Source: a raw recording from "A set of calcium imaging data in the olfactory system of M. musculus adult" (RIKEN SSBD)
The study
In vivo two-photon GCaMP imaging of sensory neurons, their axon terminals in glomeruli, and mitral/tufted cells. The collection was made to compare activity during nasal airflow with activity during odors at several dilutions.

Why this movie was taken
It is one trial of many, with benzaldehyde 1:2000 (read from the file label 'bz2000'); a companion trial uses increased nasal airflow. The signal is inferred to come from mitral/tufted cell dendrites in glomeruli; the GCaMP variant is not recorded. Artificial sniffing is inferred at one cycle per 0.6 s. Stimulus times are not recorded; onset near 43 s is inferred from signal timing in sampled trials of the series, and the offset is unknown. Both panels show the same 509 x 24 µm strip (0.66 µm per pixel, enlarged 3x). Top: gray fluorescence, fixed contrast. Bottom: dF/F against the mean of 36-41 s, 4 µm blur: black no change, red +30%, yellow +80%, white +150% or more, blue -25%, cyan -50%. There are 264 frames, 0.106 s apart, each the mean of 3 scans, covering 36.0 to 63.9 s of a 70 s recording. Detector offset is not subtracted, and motion and bleaching are not corrected. The narrow strip cuts off structures, and no individual glomerulus is labelled.

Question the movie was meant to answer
Does calcium along the strip change during the odor trial, and if so where, when, in which direction and with what relation to the sniff cycle?

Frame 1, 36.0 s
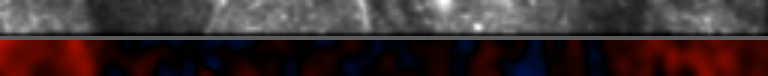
The strip crosses the glomerular layer of the olfactory bulb, where axons of sensory neurons sharing one odorant receptor converge and release glutamate onto the tufted apical dendrites of mitral and tufted cells. Those cells carry the output to the cortex, while local periglomerular and short-axon cells restrain them. GCaMP, inferred to be in mitral/tufted cells, reports calcium entering their dendrites during synaptic drive and spiking. The textured bright patches are probably dendritic tufts of several glomeruli, and the dim gaps the tissue between them; the few brighter spots could be cell bodies or thick dendrites.

In other work, airflow alone entrains the olfactory bulb, mainly because receptor neurons sense air pressure (PMC8007577); background odor could add to it. The trial asks how dilute benzaldehyde alters that ongoing activity, by excitation, by inhibition, or by changing its timing.

At this moment, inferred to precede odor, the dendrites are not uniformly quiet. The patches at the two ends of the strip carry calcium about 10 to 15% above their own 36-41 s mean, and nearly 20% in their brightest parts, while the patches between stay near theirs. That mean itself includes ongoing activity, so this is a momentary high, perhaps a sniff-driven or spontaneous burst. One frame cannot show sniff phase, and slow drift remains possible.

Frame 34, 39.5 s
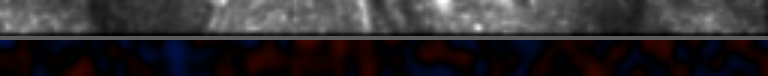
The dendritic tufts at both ends of the strip fill with calcium and clear it about every 0.6 s, the inferred sniff period, so the early elevation was probably the crest of a cycle. The tuft next to the wider dim gap crests at 36.6, 37.7 and 38.4 s, 7 to 9% above its mean, with weak crests near 37.2, 39.0 and 39.6 s, and sinks to 5 to 11% below it in between. The opposite end tuft crests at 36.5, 37.2 and 37.8 s, up to 12%, then swings less. The patch with the bright spots cycles too, by only 3 to 6%, and crests 0.2 to 0.3 s before the tufts. By 39.5 s every patch sits near its mean.

A steady rhythm with its own timing in each patch fits receptor neurons driven by airflow at every sniff, followed by calcium extrusion and local inhibition. The tissue stays in register, so sideways movement is an unlikely cause, although small focus changes remain possible, and without an airflow trace the locking is inferred. Because this precedes the inferred odor onset, swings of about 10% belong to ongoing activity, and a convincing odor response should be larger or outlast a cycle.

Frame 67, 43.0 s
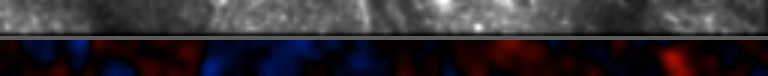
The bulb keeps cycling at the sniff period while a weak, slower rise passes along the strip. From 40.6 to 41.4 s the low points lift slightly in most patches, and calcium in the wider dim gap climbs to about 12%, with parts near 15%, before falling back to a few percent by 41.8 s. That gap shows no clear 0.6 s rhythm, so its rise may be a diffuse network or out-of-focus dendritic signal, though movement could contribute.

On top of this the end tuft next to the gap crests near 40.1, 40.8, 41.3 and 42.6 s, about 6 to 7% above its mean, and falls as low as 10% below it at 42.2 to 42.3 s. The patch with the bright spots crests every cycle from 40.0 to 42.9 s, at 3 to 7%, rather than staying raised. This repetition fits airflow reaching the receptor neurons at each sniff.

At 43.0 s the broad middle patch lies about 3% below its mean, and a small part of the tuft at the other end rises to roughly 20%, where fine processes also brighten. This could be early odor drive onto a few dendrites, but one brief sample near the inferred onset cannot separate it from ongoing fluctuation.

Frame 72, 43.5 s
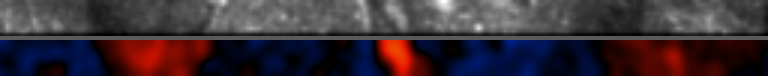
Within about 0.2 s the dendrites switch from small fluctuation to a fast, place-specific rise, probably the first odor-driven input. The slanted processes between the broad middle patch and the patch with bright spots stir at 43.4 s, then jump to about 30% above their mean, and 40% at their core, at 43.5 s and brighten in raw fluorescence, as expected for a dendrite bundle taking in calcium. The wide dim area joins at 43.5 s, reaching roughly 15 to 25%. Its rise stops sharply at its borders, so it is probably a glomerulus with low resting fluorescence rather than the simple gap I called it earlier.

The small focus in the far end tuft persists from 43.0 s at about 20%, while the opposite end tuft, next to the low-fluorescence glomerulus, rises to about 7% at 43.1 to 43.2 s and falls below its mean, as in its earlier cycles. The two large middle patches also dip, by 2 to 5%. That dip begins before the sharp rise and matches the size and timing of the bright-spot patch's earlier lows, so it is probably a sniff-cycle trough rather than inhibition triggered by these responders.

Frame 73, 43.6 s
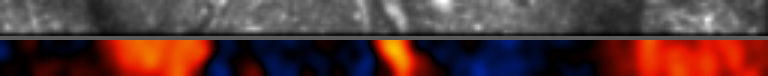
The far end tuft now joins the response as a whole. At 43.5 s its calcium was only slightly raised around the small focus, but one frame later nearly all of it sits about 20 to 40% above its mean, and its fine processes brighten in raw fluorescence. The rise drops by about half across the border with the narrower dim gap, as expected if the dendrites of one glomerulus share receptor-neuron input, with some signal spilling over. In other work, gap junctions and glutamate spillover help synchronize such dendrites, which could explain the near-simultaneous filling.

The two earlier responders keep climbing, the low-fluorescence glomerulus to about 40% and the core of the slanted dendrites to 65 to 70%. The tuft follows them by roughly one frame, perhaps because its input is weaker or arrives later in the sniff. The patch with the bright spots is due a crest now on its earlier 0.6 s rhythm, yet stays about 3% below its mean, and the broad middle patch also stays slightly low. Neither a field-wide brightness change nor a general sniff-driven rise explains this. The missing crest could mean inhibition or lost airflow drive.

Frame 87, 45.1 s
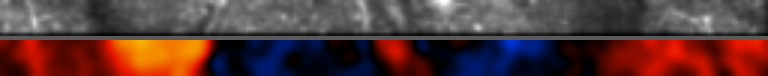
The responders now diverge in time course, as expected when glomeruli receive different receptor input and local inhibition. Calcium in the far end tuft and the slanted dendrites peaks together near 43.9 s, at about 65%, with the core of the dendrites near 90%. The slanted dendrites then drop to about 15% by 44.6 s before a small rebound, while the tuft shows a second crest of 54% at 44.4 s and falls to 20-25% by 45.1 s. Receptor adaptation or periglomerular feedback could produce this early peak and fade.

The low-fluorescence glomerulus keeps its drive and takes up calcium in pulses: 56% at 43.7 s, then 74% at 44.3 and 44.9 s, with lows of 42 to 46% between. Three crests at the sniff period suggest odor reaching its receptor neurons with each sniff. In the companion airflow trial this glomerulus barely responds, so its drive here is probably the odor itself. A fine process in the opposite end tuft, probably one dendrite, pulses too, at 43.8, 44.4 and 45.0 s.

The large middle patches stay below their means, deepest beyond the bright spots at about 10%, and the bright-spot patch loses its usual sniff-period swings. A sniff trough would have ended by now, so inhibition or lost airflow drive is favored, though bleaching could contribute to the drop.

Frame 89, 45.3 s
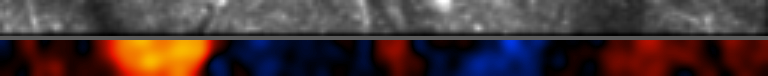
The responding glomeruli pass through a sniff-cycle low, but not all at the same moment. Calcium in the far end tuft falls from about 22% to 9% above its mean across nearly its whole area, and the fine process in the opposite end tuft from about 23% to 8%. Both last crested near 45.0 s, so more than half of each rise is lost within about 0.2 s, probably as calcium is cleared after a brief input, although the unknown GCaMP variant limits how precisely spiking can be timed. The slanted dendrites dip to 9% and begin to turn up.

The low-fluorescence glomerulus dips first, from 51% to 41% at 45.2 s, and has refilled to about 57% by 45.3 s while the tufts are still falling. Its dendrites lead those of the tufts by about 0.1 to 0.2 s, as expected if their receptor input arrives earlier in the sniff, and dimming of the whole field cannot explain the other declines. For the far tuft the low comes on top of a continuing decline; whether it rebounds in the next cycle will show how much drive is left. The large middle patches remain suppressed, by 10 to 15% in the dendrites beyond the bright spots.

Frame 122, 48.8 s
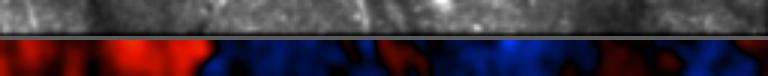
The bulb settles from a brief multi-glomerular response into one strongly pulsing glomerulus amid lasting suppression. The low-fluorescence glomerulus fills and clears every 0.6 s, once per inferred sniff: its crests slide from 64% at 45.4 s to about 51% at 48.5 s, and its lows from 38% to about 25%. Odor thus probably reaches its receptor neurons with each sniff, with mild adaptation or feedback inhibition shaving each response.

The far end tuft rebounds more weakly each cycle, from 19% at 45.5 s to 4% at 48.5 s, and parts of it are up to 10% below its mean by 48.8 s, which favors adaptation or inhibition. The slanted dendrites keep pulsing at the same period, with crests near 25% at 46.2 and 46.7 s that shrink to 15%. The opposite end tuft also pulses, most along its fine process, where crests grow from 14% at 46.8 s to 30% at 48.6 s.

The patch beyond the bright spots stays 10 to 15% below its mean and its sniff-period swings are almost gone, under 1% where they were 3 to 4% before. Losing the rhythm as well as the level fits inhibition or lost airflow drive better than bleaching. In other work, suppressed calcium in these dendrites usually came with less glutamate input (PMC8059884), so the loss may begin at the receptor terminals.

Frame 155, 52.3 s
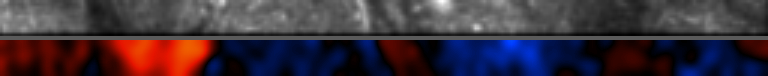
The low-fluorescence glomerulus keeps answering nearly every sniff at the same strength, so its receptor-neuron input has stopped adapting. Its calcium crests at 55 to 63% six times between 49.1 and 52.0 s, about 0.6 s apart, and clears to 25 to 33% in between; the rise is strongest beside the broad middle patch. Lows that never reach the mean suggest that some drive, or slowly cleared calcium, carries over from sniff to sniff.

The adjacent opposite end tuft pulses at the same period but crests about 0.15 s later and less evenly. Its fine process reaches 28, 38, 20, 34 and 32% on successive sniffs from 49.2 to 51.7 s, then only 11% at 52.2 s. Such variable size on a fixed beat fits weaker, fluctuating receptor input, perhaps from airflow, with small focus shifts possibly adding to it. The slanted dendrites revive briefly to about 20% at 50.9 s, and the far end tuft swings only between a few percent below its mean and 10% above it.

The patch beyond the bright spots remains 10 to 12% below its mean, nearly 20% in its deepest part, with barely 1% left of its sniff rhythm. The broad middle patch is only 2 to 4% low. Neighbors pulsing at full size show that sniffing continues, so this silence is local inhibition or lost input.

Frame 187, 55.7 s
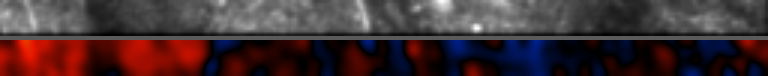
The low-fluorescence glomerulus pulses with five more sniffs and then misses one, as might happen if the odor is leaving the nose. Its calcium crests at 59 to 64% at 52.6, 53.3, 53.8, 54.4 and 55.1 s, with lows of 27 to 35% between. After the last crest it falls past that low, to 30% at 55.4 s and 19% at 55.7 s, just when the next crest is due. A missed pulse is hard to explain by gradual adaptation; odor removal with calcium clearance fits, or one weak sniff.

The slanted dendrites and the narrower dim gap drop together with it, from about 10% at 55.1 to 55.2 s to their means by 55.7 s, which supports a shared loss of odor. At the same time suppression eases: the bright-spot patch rises from about 5% below its mean to its mean at 55.5 to 55.6 s, and the broad middle patch moves slightly above its own at 55.7 s. Recovery this quick argues against bleaching as the main cause and fits release from inhibition or returning airflow drive.

The opposite end tuft keeps its own beat. Its fine process crests at about 30%, with parts at 40%, at 55.3 s and is rising again at 55.7 s, so sniffing itself has not stopped.

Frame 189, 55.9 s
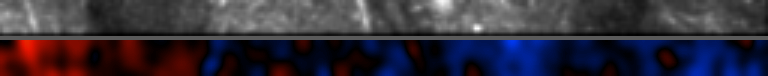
The low-fluorescence glomerulus keeps losing calcium, as expected if its dendrites are clearing calcium with little new receptor-neuron input. Its signal falls in two successive steps from about 19% to 6% above its mean, with parts already at the mean. More than a full inferred sniff period has passed since its last crest at 55.1 s, and the pulse due near 55.7 s never came, so odor leaving the nose is more likely than the ordinary low between two sniffs.

The other glomeruli dip as well. The broad middle patch returns to its mean, the patch beyond the bright spots sinks again to about 13% below its mean, and the far end tuft falls to about 6% below. The easing of suppression I noted at 55.7 s was therefore the crest of a cycle, the kind of sniff-driven pulse this patch had lost during the odor, rather than a steady release. In the opposite end tuft, the fine process crests at about 32% at 55.8 s and falls to 19% by 55.9 s together with the dendrites around it, so that tuft is still following its own sniff rhythm.

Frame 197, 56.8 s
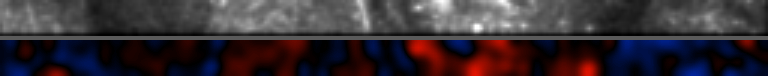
The odor-driven glomerulus stays off while its formerly suppressed neighbors regain their sniff rhythm, so the bulb is probably leaving its odor state. Calcium in the low-fluorescence glomerulus comes within a few percent of its mean by 56.0 s and stays there through 56.8 s. Nearly three inferred sniff periods have passed since its last crest, which favors lost odor drive over a brief pause.

The bright-spot patch pulses again: it crests about 3% above its mean at 56.1 s, dips below it at 56.5 s, and reaches about 8% at 56.7 to 56.8 s, with foci near 20%, including dendrites recently below their mean. With the rise at 55.5 to 55.6 s, the spacing is 0.6 s and each crest is higher, which fits returning sniff-driven input, perhaps with less inhibition. The broad middle patch crests more weakly, at 7% near 56.2 to 56.3 s.

The opposite end tuft crests once more, its fine process reaching 17% at 56.4 s, and falls to its mean by 56.7 s. Small spots in the bright-spot patch sharpen by 56.7 to 56.8 s, so a focus shift could add to its rise. The far end tuft remains at or below its mean, so recovery is not uniform.

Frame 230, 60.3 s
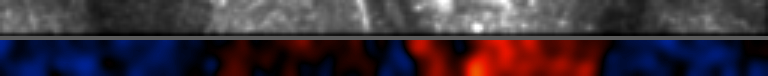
The bulb now shows the reverse of its odor pattern: the bright-spot patch, suppressed for much of the odor period, becomes the most active, while the glomerulus that odor drove longest falls quiet. The bright-spot dendrites fill and clear on every inferred sniff, cresting at 14 to 19% at 57.4, 57.9, 58.6, 59.1, 59.7 and 60.3 s, with foci above 30%, and clearing to 0 to 5% between. These swings are about twice their pre-odor size and spread over the patch in the same pattern, which argues for real calcium rather than movement and fits restored airflow drive or rebound from inhibition. A fixed focus at the brightest spot stays raised even at the lows, beside a small negative area, so a focus shift probably adds to the raised baseline.

The broad middle patch stays 5 to 12% above its mean until 59.9 s, then weakens. The low-fluorescence glomerulus rises only to about 5 to 9% between 57.2 and 58.7 s before sinking about 5% below its mean by 60.3 s, perhaps through lingering adaptation or inhibition. Both end tufts keep cycling, crest 0.2 to 0.3 s after the bright-spot patch, and are below their means at 60.3 s.

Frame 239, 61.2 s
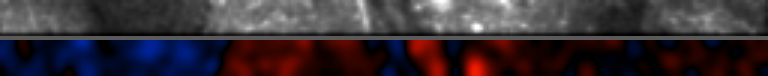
The bright-spot patch goes on filling with calcium and clearing it once per inferred sniff. Its dendrites average about 16% above their mean at 60.3 to 60.4 s, with broad parts near 25%, fall to about 2% by 60.7 s, refill to 16% at 60.9 s and drop to 6% at 61.2 s. This continues the 0.6 s rhythm that resumed after the odor response ended and fits airflow drive to receptor neurons, followed by calcium clearance or local inhibition. The brightest spot stays raised through the lows, so part of its signal is probably a lasting focus shift.

Other glomeruli keep the same period with different timing. The opposite end tuft crests at about 8% at 60.6 s, as the bright-spot patch falls, and only weakly, still below its mean, at 61.1 to 61.2 s. The far end tuft climbs from about 8% below its mean at 60.8 s to slightly above it at 61.2 s, and the broad middle patch reaches 7% then, also as the bright-spot patch falls. Later input within the sniff would explain this order. The low-fluorescence glomerulus sinks to about 8% below its mean and shows almost no rhythm.

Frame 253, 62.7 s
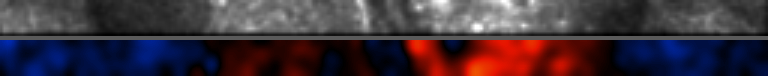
The bright-spot patch keeps filling with calcium and clearing it at the sniff rate. It crests at 13% above its mean at 61.5 s, 15% at 62.2 s and 18% at 62.7 s, with broad dendritic areas at 25 to 30% in the last crest, and clears to 2 to 4% at 61.3, 61.9 and 62.5 s. With the earlier peaks this makes five rises since 60.3 s, some 0.6 s apart, as expected for restored sniff-driven receptor input, although without an airflow trace locking stays inferred.

Both end tufts run about 0.2 s behind. They rise to 3 to 6% at 61.8 s and to their means near 62.4 s, each time as the bright-spot patch is clearing, and lie 5 to 9% below their means near its crests. The same order was present before the odor, which suggests that these glomeruli receive input at different sniff phases, although mutual inhibition through local interneurons could sharpen it. No sideways tissue movement at this rhythm is evident, but small changes in focus could contribute. The low-fluorescence glomerulus stays 5 to 9% below its mean throughout, with no return of its odor-period drive.

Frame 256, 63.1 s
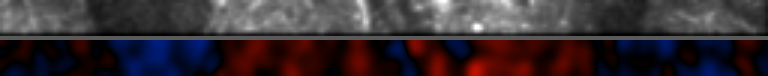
The bright-spot patch ends another cycle: its dendrites clear calcium over about 0.3 s, probably because receptor-neuron input pauses between sniffs, perhaps helped by local inhibition. The signal averages 18% above its mean at 62.8 s, fades to 13% by 62.9 s and reaches about 5% by 63.1 s. That low comes about 0.6 s after the one at 62.5 s, again matching the inferred sniff period. The focus at the brightest spot lags, as before, and may include movement or a focus shift.

The other patches crest later in the cycle. The broad middle patch climbs from 4% at 62.7 s to 9% at 62.9 s and is back at 4% by 63.1 s. Both end tufts recover from 6 to 8% below their means to just above them at 62.9 s, then dip again, the far one to about 7% below. All three therefore follow the bright-spot patch by 0.1 to 0.2 s and then fall with it, which favors a later phase of input over simple release from its inhibition. The low-fluorescence glomerulus stays 6 to 7% below its mean.

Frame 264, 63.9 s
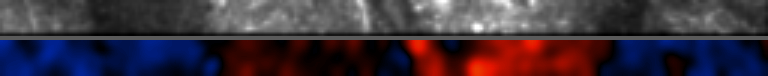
The bright-spot patch completes another calcium cycle and begins the next as the movie ends, as expected if sniff-driven receptor input has resumed. From its low of 5% at 63.1 s it jumps to 13% within one frame and crests at 16% by 63.3 s, clears to about 2% at 63.7 s, then refills to 16% at 63.9 s, with broad parts near 25%. That makes about seven rises since 60.3 s, some 0.6 s apart; sniff locking remains inferred, and small focus changes could add to it.

The broad middle patch again peaks later, at 63.5 to 63.7 s. Both end tufts crest near 63.6 s, 0.2 to 0.3 s after the bright-spot patch, and are lowest around 63.1 to 63.3 s and again at 63.8 to 63.9 s. A fixed delay on every cycle favors different input phases over inhibition by the bright-spot patch.

The low-fluorescence glomerulus, the one most excited during the inferred odor period, stays about 8% below its mean, probably through lingering adaptation or inhibition. In the companion airflow trial, where it was not excited, it ends slightly above its mean, so bleaching alone is unlikely.

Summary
In olfactory bulb glomeruli, receptor-neuron axons excite mitral/tufted dendrites while local interneurons restrain them; GCaMP, inferred to be in those dendrites, reports the resulting calcium. From 36 to 43 s both end tufts and the bright-spot patch cycled every 0.6 s, with swings of 5-20%. At 43.4-43.6 s, near the inferred odor onset, calcium rose in the slanted dendrites, a low-fluorescence glomerulus and the far end tuft, reaching 65-75% by 43.9-44.3 s. The bright-spot patch fell, by 10-12% at its most suppressed part, and almost lost its 0.6 s rhythm.

The far tuft and slanted dendrites faded within about 2 s to small sniff-period pulses. The low-fluorescence glomerulus pulsed on nearly every inferred sniff for about 12 s, with crests of 50-75% and lows of 25-45%, missed the pulse due near 55.7 s, and came within a few percent of its mean by 56.0 s, probably as odor left. The bright-spot rhythm then returned at about twice its earlier size, while the low-fluorescence glomerulus settled about 7% below its mean.

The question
Largely answered. Calcium changes by place, direction and rhythm. The frame at 43.6 s shows three sites rising beside slightly lowered middle patches; 52.3 s shows one glomerulus still excited and the bright-spot patch suppressed; 60.3 and 63.9 s show the reversal. Opposite signs in neighboring patches rule out field-wide brightness change or bleaching as the sole cause.

Activity follows a 0.60 s period throughout, equal to the inferred artificial sniff. The low-fluorescence glomerulus carries this rhythm clearly only during the odor response, the bright-spot patch mainly outside it, and the end tufts before, during and after. Such place-specific switching is hard to explain by tissue movement, although without an airflow trace the absolute sniff phase is unknown. In the companion airflow trial both end tufts rise and the bright-spot patch keeps pulsing, while the low-fluorescence glomerulus barely responds, so its excitation here is probably odor. Odor timing is inferred from a single trial; blanks and repeats are still needed.

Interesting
1. Odor nearly abolishes sniff-period calcium in the bright-spot patch, then it returns doubled. In other work, suppressed calcium in these dendrites usually came with reduced glutamate input (PMC8059884), so the loss may be presynaptic. Confidence in the loss and return is high, in the cause low; a focus shift probably adds to the raised baseline after 56 s. Glutamate imaging in the same patch would test this.

2. Responders sharing an onset differ in duration: about 2 s for the main response of the far tuft, 12 s in the low-fluorescence glomerulus. The far tuft is also driven by airflow alone, so receptor adaptation or local inhibition could differ between them. Confidence in the time courses is high, in the cause low. Imaging receptor-axon calcium, with and without GABA receptor blockers, would locate the difference.

3. The end tufts crest about 0.2 s after the bright-spot patch before odor, after it, and in the companion trial. A delay that stable suggests fixed differences in input phase rather than mutual inhibition set up by odor. Confidence is moderate. Recorded airflow, shifted sniff periods and brief airflow pauses would test phase locking.

